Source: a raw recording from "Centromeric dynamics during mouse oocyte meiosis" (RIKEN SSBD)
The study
The collection holds confocal time-lapses of mouse oocytes in meiosis, on SUMO, PIAS ligases, Sgo2 and PP2A at centromeres, and on centromeric cohesion.

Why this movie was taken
It is one of several recordings of oocytes expressing dominant-negative PIAS tethered to kinetochores through a Rec8 fragment. Here the fragment is, by its name, non-cleavable (mNeonGreen-PIAS(dn)-Rec8f(nc)-CENP-C); companion movies use a version named as cleavable, presumably for comparison. Left panel: green is mNeonGreen on the fusion, magenta is H2B-mCherry (chromosomes), a maximum projection of 10 planes 2.6 µm apart, so depth is lost. Right panel: transmitted light, middle plane only. Field 30 µm, 0.119 µm per pixel. 144 frames, about 5.6 min apart, 0 to 800.6 min; 17 are missing and black. The stage at the first frame and any treatment times are not recorded. Whole-field jumps are probably microscope re-centring. Images are smoothed, with gamma 0.8 and one fixed contrast per channel; a weak channel can show mostly background. Bleaching is uncorrected.
Question the movie was meant to answer (inferred): in an oocyte expressing the non-cleavable fusion, where and when is the green signal seen, and how do the chromosomes behave over time?

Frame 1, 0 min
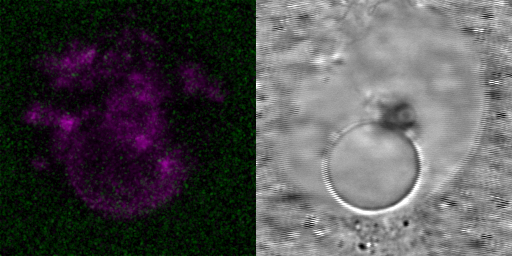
This is a fully grown mouse oocyte still in prophase I arrest, with its nucleus (germinal vesicle) intact. Transmitted light shows smooth nucleoplasm with a visible edge against granular cytoplasm, and a round nucleolus about 11 µm across; the small dark body beside it I can't identify. H2B-mCherry marks decondensed chromatin: a faint partial shell around the nucleolus, with brighter patches there and elsewhere in the nucleus, some probably heterochromatin. No separate bivalents are resolved.

Normally, falling cAMP lets CDK1 activate, the nuclear envelope breaks down, chromosomes condense, and a spindle aligns the bivalents. At anaphase I, separase cleaves Rec8 cohesin along the arms, while Sgo2-PP2A protects it at centromeres until meiosis II.

PIAS proteins are SUMO ligases. The fusion uses CENP-C to bring a dominant-negative PIAS to kinetochores, probably to impair SUMOylation locally. The Rec8 linker would let separase release the PIAS in the cleavable version; the non-cleavable one should keep it there through anaphase, so comparing them could test when PIAS activity matters.

The mNeonGreen channel shows only scattered noise, with no centromeric foci. The fusion is therefore undetectable now, perhaps because it has not yet accumulated, though weak expression is also possible.

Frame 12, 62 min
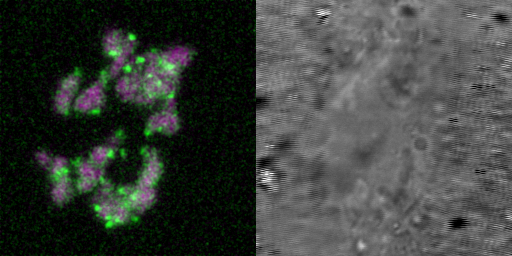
The oocyte has resumed meiosis. Its nuclear envelope broke down between 22 and 28 min: the nuclear edge and the large nucleolus, both still visible at 22 min, are gone by 28 min, leaving only a small ring-like remnant as granular cytoplasm begins to mix into the former nuclear space. CDK1 activation probably drove both this and the condensation that followed, as H2B-mCherry resolved from diffuse chromatin into compact bodies, some probably single bivalents.

mNeonGreen foci first show at 34 min, just after breakdown, and are much brighter by 50 min. This weakens my earlier suggestion that the fusion had simply not accumulated: it was more likely already in the cytoplasm, too dilute to see and kept out by the envelope, then captured through CENP-C, although continuing synthesis could contribute. By 62 min many foci cap chromosome ends, as expected for telocentric mouse centromeres, and some bodies carry foci at opposite ends, like paired homologues. Weaker signal along chromosome bodies suggests some binding beyond centromeres. The chromosomes remain in scattered clusters, with no metaphase plate.

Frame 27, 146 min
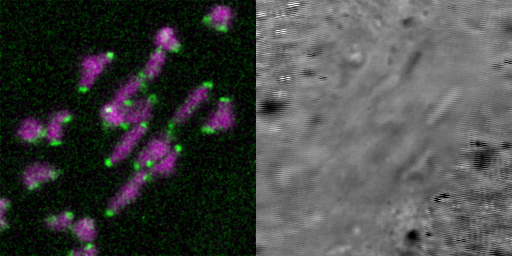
The oocyte has entered prometaphase I: its clustered chromosomes separate into individual bivalents, and several come under opposing pull. By 90 min some form rods with mNeonGreen foci at opposite tips, and by 146 min several central rods, about 6 µm long in projection, lie parallel. Their shared axis implies a bipolar spindle, with microtubules (unlabelled here) probably pulling homologous kinetochores apart while arm cohesion and chiasmata resist. The axis also tilts over the interval, by rotation of either spindle or oocyte.

Attachment remains uneven. Compact peripheral bivalents, some with both foci on one side, may not yet be bioriented, although projection could foreshorten them. Chromosomes stay scattered beyond the field, with no metaphase plate and no clear homologue separation.

The fusion persists at centromeres while its arm signal fades relative to H2B-mCherry, so the arm binding seen earlier was probably weak or transient, though bleaching may contribute. Without a control, I can't attribute this behaviour to PIAS inhibition.

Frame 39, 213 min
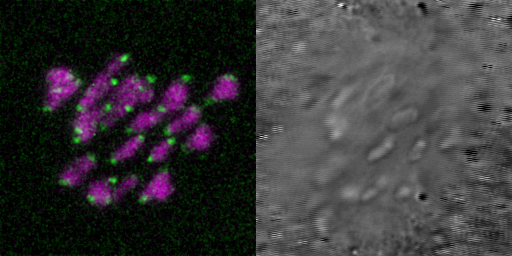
The oocyte remains in prometaphase I, but its bivalents are gathering and more of them now share one axis. Outlying groups draw in mainly between 179 and 202 min, so that by 213 min the visible set lies within the field, having run past its edges at 146 min. Microtubules and kinesins probably drive this congression inside the spindle, whose presence is supported by a granule-poor zone around the chromosomes.

Most bivalents now carry mNeonGreen foci at opposite ends, consistent with spreading biorientation, although compact bodies at the periphery remain ambiguous. They still spread at least as far along the shared axis as across it, so this is not a metaphase plate. Several rods are only about 4 µm long, perhaps because tension fluctuates, though I can't follow individual bivalents.

Homologues remain joined, as expected before separase cleaves arm cohesin. The fusion persists at centromeres, but its non-cleavable linker remains untested before anaphase.

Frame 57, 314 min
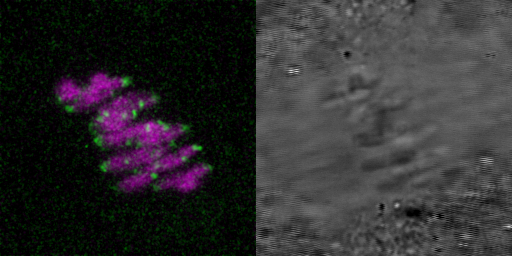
The oocyte has aligned its bivalents into a metaphase I-like plate, though a loose one. First, more bivalents come under strong opposing pull: by 263 min one central rod spans about 9 µm between its mNeonGreen-marked ends, against about 4 µm for several rods at 213 min. Fine streaks parallel to the rods in the granule-poor zone probably mark spindle microtubule bundles.

Until 280 min the bivalents remain staggered along the spindle. By 297 min they have gathered into an oblique band, roughly halving their spread along the axis, probably through kinetochore pulling and chromokinesin pushing. Spindle tilt in depth could exaggerate this, but the band persists at 314 min, when long rods are visible again.

At 314 min the plate is less tidy than at 297 min, with staggered bivalents and some foci inside the band. Its axis has also turned. I see no two separating chromosome sets, so arm cohesion probably still holds. The fusion remains at centromeres, its linker untested.

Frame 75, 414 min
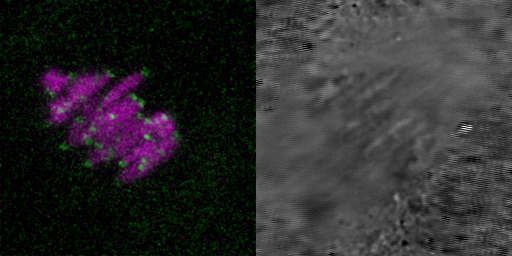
The oocyte holds metaphase I: its bivalents stay under opposing pull in a loose plate and their homologues have not separated. Many rods still carry mNeonGreen foci at opposite ends, some about 9-10 µm apart, so arm cohesion and chiasmata probably still resist the spindle.

The plate keeps fluctuating without a lasting trend. At 325-336 min a compact body sits apart at its edge, but it rejoins its neighbours by 347 min. The plate's short dimension is about 12-13 µm at 342-353 min, about 10 µm at 364-375 min, nearly 12 µm at 386 min and about 10 µm again at 398-409 min, although a rounded body lies off it toward one pole at 398 min; kinetochore pulling probably keeps shifting individual bivalents. The shared axis turns by roughly 20°, and the granule-poor zone and its fibre-like streaks stay around the plate, so the spindle or the whole oocyte is rotating.

At about 6.5 h after envelope breakdown, this wait need not be abnormal, since mouse oocytes often take longer to reach anaphase I. APC/C has probably not yet freed enough separase. The fusion remains centromeric, its foci dimmer, perhaps through bleaching.

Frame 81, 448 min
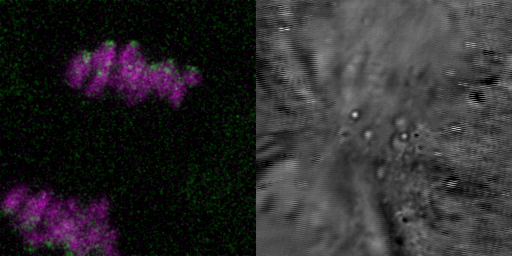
The oocyte has entered anaphase I: its homologues have come apart into two sets. Until 442 min the bivalents stay joined under tension, even as their axis turns. By then several are drawn out and the plate is about 12 µm deep, against about 9 µm at 431-437 min, perhaps as arm cohesion starts to yield. At 448 min the sets lie about 19 µm apart, so the parting is completed within one 5.6 min interval; a companion oocyte separates its homologues just as far in a single step, so this speed needs no special explanation. APC/C has probably freed separase to cleave arm Rec8, letting the spindle pull homologues poleward.

mNeonGreen foci lead at the poleward edges, more faintly in the set nearer the field's edge, with arms trailing. Some fusion thus persists after separation. This agrees with a separase-resistant linker but does not demonstrate it, because a companion oocyte with the cleavable version also shows foci just after its homologues part. Centromeric PIAS(dn) has not blocked disjunction; I see no laggards between the sets, though one is cut off.

Dark edges converge on the vesicle-bearing midzone, so a cytokinetic furrow is probably ingressing.

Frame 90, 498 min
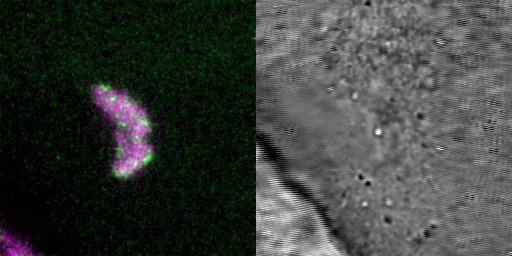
The oocyte has passed through telophase I and largely partitioned off its first polar body. The furrow suspected at 448 min is confirmed almost at once: at 453 min a sharp, deeply indented boundary already runs beside the midzone, and by 459 min a dark edge lies next to the retained chromosomes. By 498 min it is continuous, with H2B-mCherry-marked chromosomes beyond it. Abscission can't be judged here.

The retained chromosomes are still distinct, roughly parallel rods at 459 min. They clump by 465-481 min and form a crescent about 4 µm thick by 498 min, though tilt may contribute. As spindle pulling ends, chromosomes probably crowd together near the pole. A granule-poor zone between crescent and boundary probably holds midzone microtubules. I see no nucleus re-forming; mouse oocytes normally go straight to meiosis II.

The fusion loads back onto these chromosomes: its signal relative to H2B-mCherry roughly triples between 442 and 498 min, in foci on the crescent's convex side, where poleward-leading centromeres should lie, and more diffusely over the chromosome bodies. Crowding alone would concentrate both markers, so fresh binding is likely, perhaps favoured by low CDK1 activity. Companion oocytes with the cleavable version show a similar rise, so it doesn't test the linker.

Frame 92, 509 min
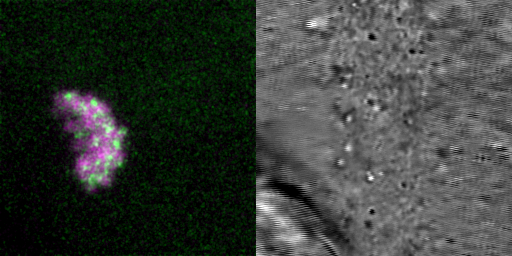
The oocyte is probably in transition from telophase I to meiosis II, and its retained chromosomes look less tightly packed. They are still a narrow crescent at 504 min, with faint H2B-mCherry on the concave side, but by 509 min the mass is about 5-6 µm thick, against about 4 µm before. Chromosomes may be loosening as the anaphase spindle gives way to a new one. A tilt that shows the crescent more face-on could also explain this, especially because mNeonGreen foci now lie across the mass as well as along its outer curve. The mass also seems nearer the polar-body boundary, which rotation could likewise produce.

The granule-poor zone persists between chromosomes and boundary, with faint streaks at 504 min that may be remaining or reassembling microtubules. I see no nuclear edge or decondensation, consistent with direct entry into meiosis II.

The fusion's loading levels off about an hour after anaphase onset: by 504-509 min its signal relative to H2B-mCherry is more than three times that of late metaphase I, as bright foci over a raised chromosome-wide signal.

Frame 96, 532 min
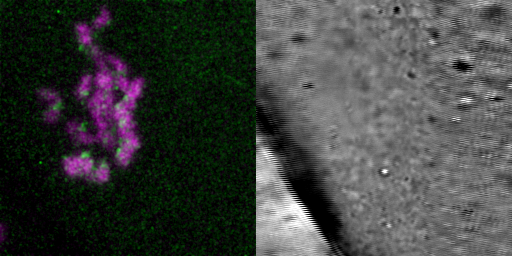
The oocyte has moved into what is probably prometaphase II: its retained chromosome mass opens up and breaks into separate bodies. The mass broadens by 515 min, forms an open C by 521 min, then disperses quickly by 526 min; at 532 min it spans about 20 µm, against 12 µm at 509 min. This exceeds what tilt would readily explain and favours the loosening suggested earlier. A new spindle is probably assembling and pushing arms outward, as the granule-poor area now surrounds most of the chromosomes. No metaphase plate or nuclear edge is visible.

The remaining mNeonGreen foci often face inward, on the spindle side, instead of lining the convex edge. One outlying body has two lobes with a focus between them, as expected for a dyad whose sister chromatids are still joined at the centromere.

The fusion leaves the chromosomes as they disperse: its signal relative to H2B-mCherry nearly halves between 515 and 526 min, in the foci and across the chromosome bodies. This is too abrupt for bleaching, and declustering would not remove the whole-chromosome signal, so much of the fusion loaded since anaphase probably unbinds, perhaps as CDK1 rises again. The fall needn't mean separase cleavage.

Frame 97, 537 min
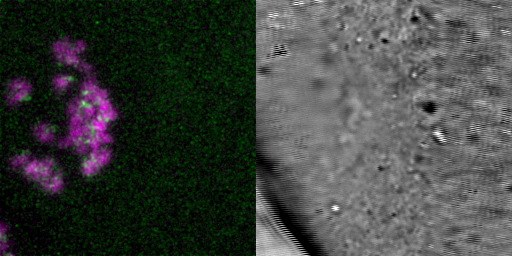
The oocyte remains in prometaphase II, and its chromosomes are still being sorted around a new spindle instead of lining up. One group near the polar-body boundary moves about 3 µm clear of the main cluster, while other small bodies sit apart on the same side. Together they form a loose arc around a chromosome-poor, smooth-cytoplasm zone. Growing microtubules there could push arms outward before kinetochores biorient, although rotation could make the arc more visible in this projection. The total span stays near 18-20 µm, so the rapid dispersal before 532 min has slowed. The main cluster stays about the same distance from the boundary, so the whole-field shift is not migration of the spindle.

mNeonGreen foci persist within the main cluster and on several outlying bodies, with no further clear dimming. The abrupt fall of the fusion by 526 min has therefore largely ended, leaving a smaller centromeric pool. Sister separation can't be judged here.

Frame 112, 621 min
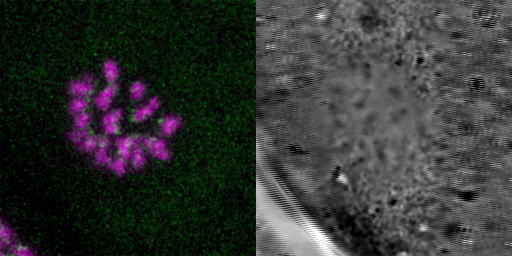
The oocyte's scattered chromosomes gather into a ring, the probable forerunner of a metaphase II plate. Their span falls from 18-20 µm to about 13-15 µm by 582 min, when single bodies encircle a nearly empty centre. More occupy the interior from 593 min, and by 621 min the outline is open and uneven. After this rapid gathering, the overall span changes little. A surrounding granule-poor area, bordered by granular cytoplasm, suggests a spindle seen roughly end-on: microtubules could exclude chromosomes from the middle first, although a prometaphase belt and a plate look alike in this projection.

I can distinguish roughly 18-20 bodies, nearer the 20 expected dyads than 40 separated sisters, so centromeric cohesion probably still holds.

The mNeonGreen foci become much fainter, many on inward-facing ends, where spindle-attached centromeres would lie. This corrects my suggestion that dimming had stopped; fusion loss, bleaching and declustering remain possible, and separase cleavage cannot be inferred.

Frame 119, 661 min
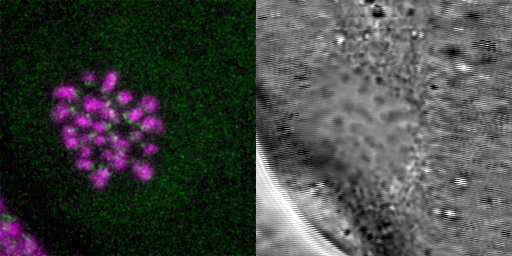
The oocyte fills its chromosome ring without forming a settled plate. By 627-638 min bodies occupy the formerly empty centre, while peripheral ones point outward with mNeonGreen foci often at their inner ends. This supports an end-on spindle, with kinetochores held inward and arms pushed out. The overall span stays near 13-14 µm, but a gap opens at 649 min and is largely closed by 661 min, so chromosomes are still being repositioned.

At 661 min I distinguish roughly 25 bodies, several of them small, which weakens my earlier inference that centromeric cohesion probably still holds. Some dyads may have split into single chromatids, a loss this fusion was probably built to test. However, resolved lobes of intact dyads, or fewer overlaps in projection, could also raise the count, which stays far below the 40 of a complete split, and I see no clear pair separating.

Weak foci persist without clear further dimming. Foci also remain on the polar body's chromosomes, so both chromosome sets retain some fusion.

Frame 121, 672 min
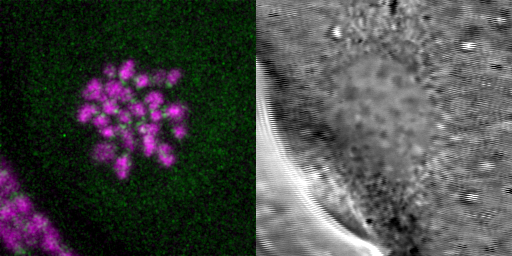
The oocyte keeps its chromosomes in a filled, rosette-like array in meiosis II, probably viewed close to the spindle axis, without starting anaphase. The array still spans about 13-14 µm, and its distance from the polar-body boundary barely changes, so the shared shift of both is re-centring or oocyte movement, not spindle migration. Individual bodies have new neighbours, but I can't follow most of them across this gap. Several at the edge point outward with mNeonGreen foci at their inner ends, as expected if microtubules hold kinetochores while arms are pushed out. The smooth, rounded granule-poor area around them fits a persisting spindle.

I again count about 25 bodies, so the higher number was not a single-frame accident. It still doesn't distinguish split dyads from resolved lobes, and no pair is seen separating.

The fusion's weak foci persist with no clear further loss, and more of the polar body's chromosomes, now in view, also carry foci.

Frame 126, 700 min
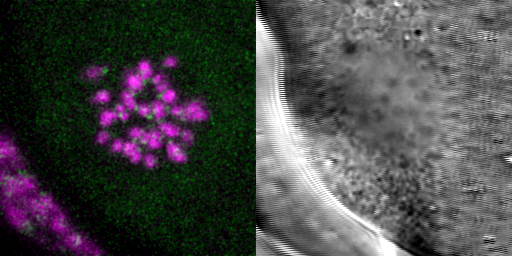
The oocyte remains in meiosis II with its chromosomes still shifting inside a persistent spindle region, about 250 min after anaphase I was first seen. The array keeps roughly 13-15 µm of span, yet its internal gaps move: by 700 min one opening lies among the bodies on the side of the array away from the polar body and a cleft crosses the middle, while one body stands clear of the rest with an mNeonGreen focus on its inward-facing end. Kinetochore pulling and arm ejection probably keep repositioning chromosomes.

I still count about 25 bodies. Premature loss of cohesion could contribute to this unrest: in other mouse oocytes, single chromatids reach the equator in meiosis II but then either oscillate between the poles or stay in the plate (PMC11442388). Unstable attachments of intact dyads could do the same, and no pair is seen parting. No two sets separate either, consistent with the usual APC/C-inhibited metaphase II arrest, though an end-on view could hide early separation along the spindle.

Weak fusion foci persist on both oocyte and polar-body chromosomes, without clear further loss.

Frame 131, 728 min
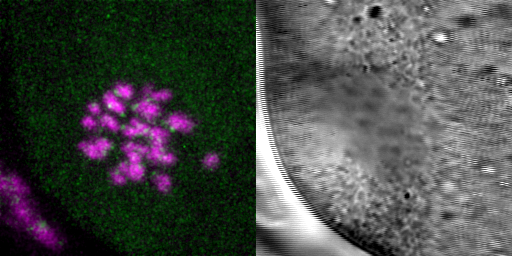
The oocyte is still in meiosis II with a persistent spindle region, but some chromosomes now leave the array while others return. Between 700 and 711 min up to three bodies stand off its upper side, all rejoining or drawing close by 722 min. At 711 min two appear on the opposite side; one soon returns, but the other stays about 4-7 µm from its nearest neighbours through 728 min, apparently beyond the granule-poor zone. This goes further than the earlier jostling and suggests that a few chromosomes lack stable attachment to both poles. A tilting spindle could also reveal chromosomes near its poles, and I can't tell whether the outlier is a dyad or a single chromatid.

The main array keeps its roughly 13 µm span. By 728 min I distinguish only about 20-22 bodies, so the earlier 25 depended partly on overlap and is weaker evidence for split dyads. No two sets separate, so anaphase II is not evident. Weak mNeonGreen foci remain in the array and polar body.

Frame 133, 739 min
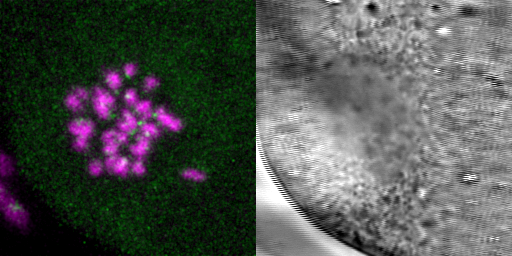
The oocyte remains in meiosis II, and its stray chromosome has not congressed: over 11 min it stays about 6-7 µm, centre to centre, from its nearest neighbours. This persistence argues against a brief excursion and for missing or unbalanced attachment to the spindle. It appears rounded at 728 min but a slender, unpaired-looking rod at 739 min, with no clear mNeonGreen focus. A lone chromatid would fit, but so would a tilted dyad seen edge-on, and bleaching may hide its centromere.

Within the array, chromosomes keep being repositioned while the overall span stays near 13-14 µm. Gaps widen on the side facing the polar body and at the far edge by 739 min. One edge chromosome extends outward as a rod with its focus at the inner end, and other foci sit between central bodies, supporting kinetochores held inward and arms pushed out. I distinguish about 20-22 bodies again, with no pair seen parting and no two sets separating, so neither sister splitting nor anaphase II is evident.

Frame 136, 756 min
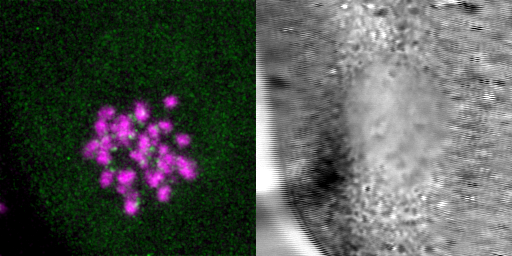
The oocyte is still in meiosis II, and its stray chromosome has probably been recaptured by the spindle. It closes from about 6-7 µm to 3-4 µm from its nearest neighbours within 6 min, and by 756 min no body lies off that side. This corrects my 739 min reading: its failure to congress was a delay, so lasting missing or unbalanced attachment is less likely. A kinetochore catching microtubules, or sliding along them, could produce such a quick return. However, its H2B-mCherry signal is already fainter and smaller at 745 min, so it may instead have moved out of the imaged depth, and I can't identify it within the array.

Another body stands about 3 µm off the opposite side at 756 min, so positioning remains unstable. The array keeps its 13-14 µm span over a rounded granule-poor zone, with weak mNeonGreen foci mostly between bodies and around an internal gap, as in an end-on spindle. I see neither sister pairs parting nor anaphase II.

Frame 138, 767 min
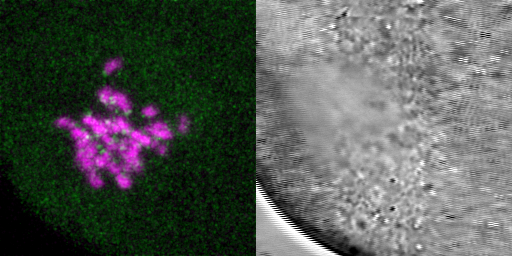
The oocyte remains in meiosis II, and its chromosomes have regrouped into a denser main array while others stand off it. One rod lies about 3 µm off on the side away from the cortex. It may be the stray seen at 756 min, since the shifted orientation of the cortical edge suggests that the oocyte has turned. A fainter body sits a similar distance off another side, and a small pair-like group is only loosely joined, so the total span reaches about 15-16 µm, against 13-14 µm before. Unstable kinetochore attachment probably continues, although arm ejection or a tilting spindle could also produce outliers.

The granule-poor zone now extends past the chromosomes on one side, with faint oblique streaks, and bodies overlap more. This suggests that the spindle is seen less end-on than before, so the denser array need not mean real congression.

mNeonGreen foci persist between the packed bodies and look slightly clearer, perhaps through crowding. I see no sister pairs parting and no two sets separating.

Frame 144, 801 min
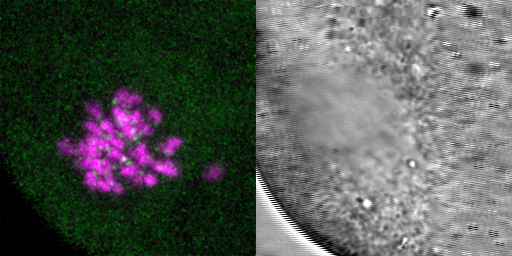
The oocyte ends the recording in meiosis II without a stable plate, because individual chromosomes keep leaving and rejoining the array. By 784 min the earlier outliers have rejoined or left the imaged depth, while another rod on the cortical side drifts from about 3 to 5 µm from its nearest neighbour by 795 min. At 801 min what is probably the same body is back at the edge, but one on the opposite side has moved from about 2 to 5 µm away, beyond the granule-poor zone. This repeated loss and recapture suggests unstable or unbalanced kinetochore attachment. Single chromatids could behave this way, but so could misattached dyads, and I see no pair parting.

The main array stays near 12-14 µm, with its internal gap wider at 784-789 min and then filled. No two sets separate, so anaphase II is not evident.

Weak mNeonGreen foci persist between bodies about 350 min after anaphase I was first seen, so some fusion remains chromosome-bound. I can't assign the disorder to retained PIAS(dn): of two companion oocytes with the cleavable version, one forms a tidy plate but the other also has straying chromosomes.

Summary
A prophase-arrested oocyte resumes meiosis when rising CDK1 activity dissolves its nuclear envelope and condenses its chromosomes. Microtubules then pull homologues against arm cohesion and chiasmata until separase cleaves arm Rec8, while protected centromeric cohesion should keep sisters paired.

Here the envelope broke down between 22 and 28 min. Bivalents condensed by 62 min, came under opposing pull by 90-146 min and formed a loose plate from about 297 min. Homologues separated between 442 and 448 min, about 7 h after breakdown; a deep furrow was visible by 453 min and the polar body was largely partitioned by 498 min. The oocyte entered meiosis II without a visible nucleus: its retained chromosomes crowded into a crescent, dispersed by 532 min, then gathered into a ring by 582-621 min. The ring filled into an array that stayed about 12-15 µm wide, probably seen near the spindle axis. Individual chromosomes repeatedly left and rejoined it until 801 min, without a settled plate or visible anaphase II.

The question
The movie answers where and when, but not what the linker does. The fusion was undetectable at 0 min, appeared as foci at 34 min, brightened by 50 min with weak arm signal, and then concentrated at centromeres while declining. Foci remained through anaphase I. Relative to H2B-mCherry, the signal then more than tripled to a maximum at 504-509 min, nearly halved between 515 and 526 min and declined slowly by 621 min. Weak foci persisted on oocyte and polar-body chromosomes (700 min) and in the oocyte's array at 801 min.

Persistence does not show separase resistance: two companion oocytes with the cleavable version also brightened after anaphase I, and foci were visible in one of them just after separation. Homologues separated here, but meiosis II chromosomes stayed disordered. One cleavable companion made a tidy metaphase II plate, another had straying chromosomes, and two other non-cleavable ones strayed often or rarely, so this oocyte cannot assign the disorder to retained PIAS(dn). Sister cohesion is unresolved.

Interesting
1. The fusion reloaded onto chromosomes after anaphase I (448-509 min) and left as they dispersed (515-526 min). Low CDK1 activity at exit may favour chromatin binding. I am confident of the pulse, which recurs in companions with either linker, but not of its cause. Test with CDK1 inhibition, FRAP and a CENP-C fragment alone.

2. Chromosomes aligned and separated in meiosis I but kept straying in meiosis II (700-801 min). Weakened centromeric cohesion or unstable attachment could explain this; single chromatids in mouse oocytes can oscillate between the poles (PMC11442388). I am confident of the straying, not its cause. Count centromeres in spreads across many oocytes of each construct and uninjected controls.

3. Foci stayed weak late, yet cytoplasmic mNeonGreen signal at 700-801 min is several times that at 414 min, against a dark exterior. A growing soluble pool that no longer loads centromeres fits better than bleaching alone. Confidence is moderate; autofluorescence or imaging depth could contribute. Measure unprocessed intensities in uninjected oocytes and blot for fragments.

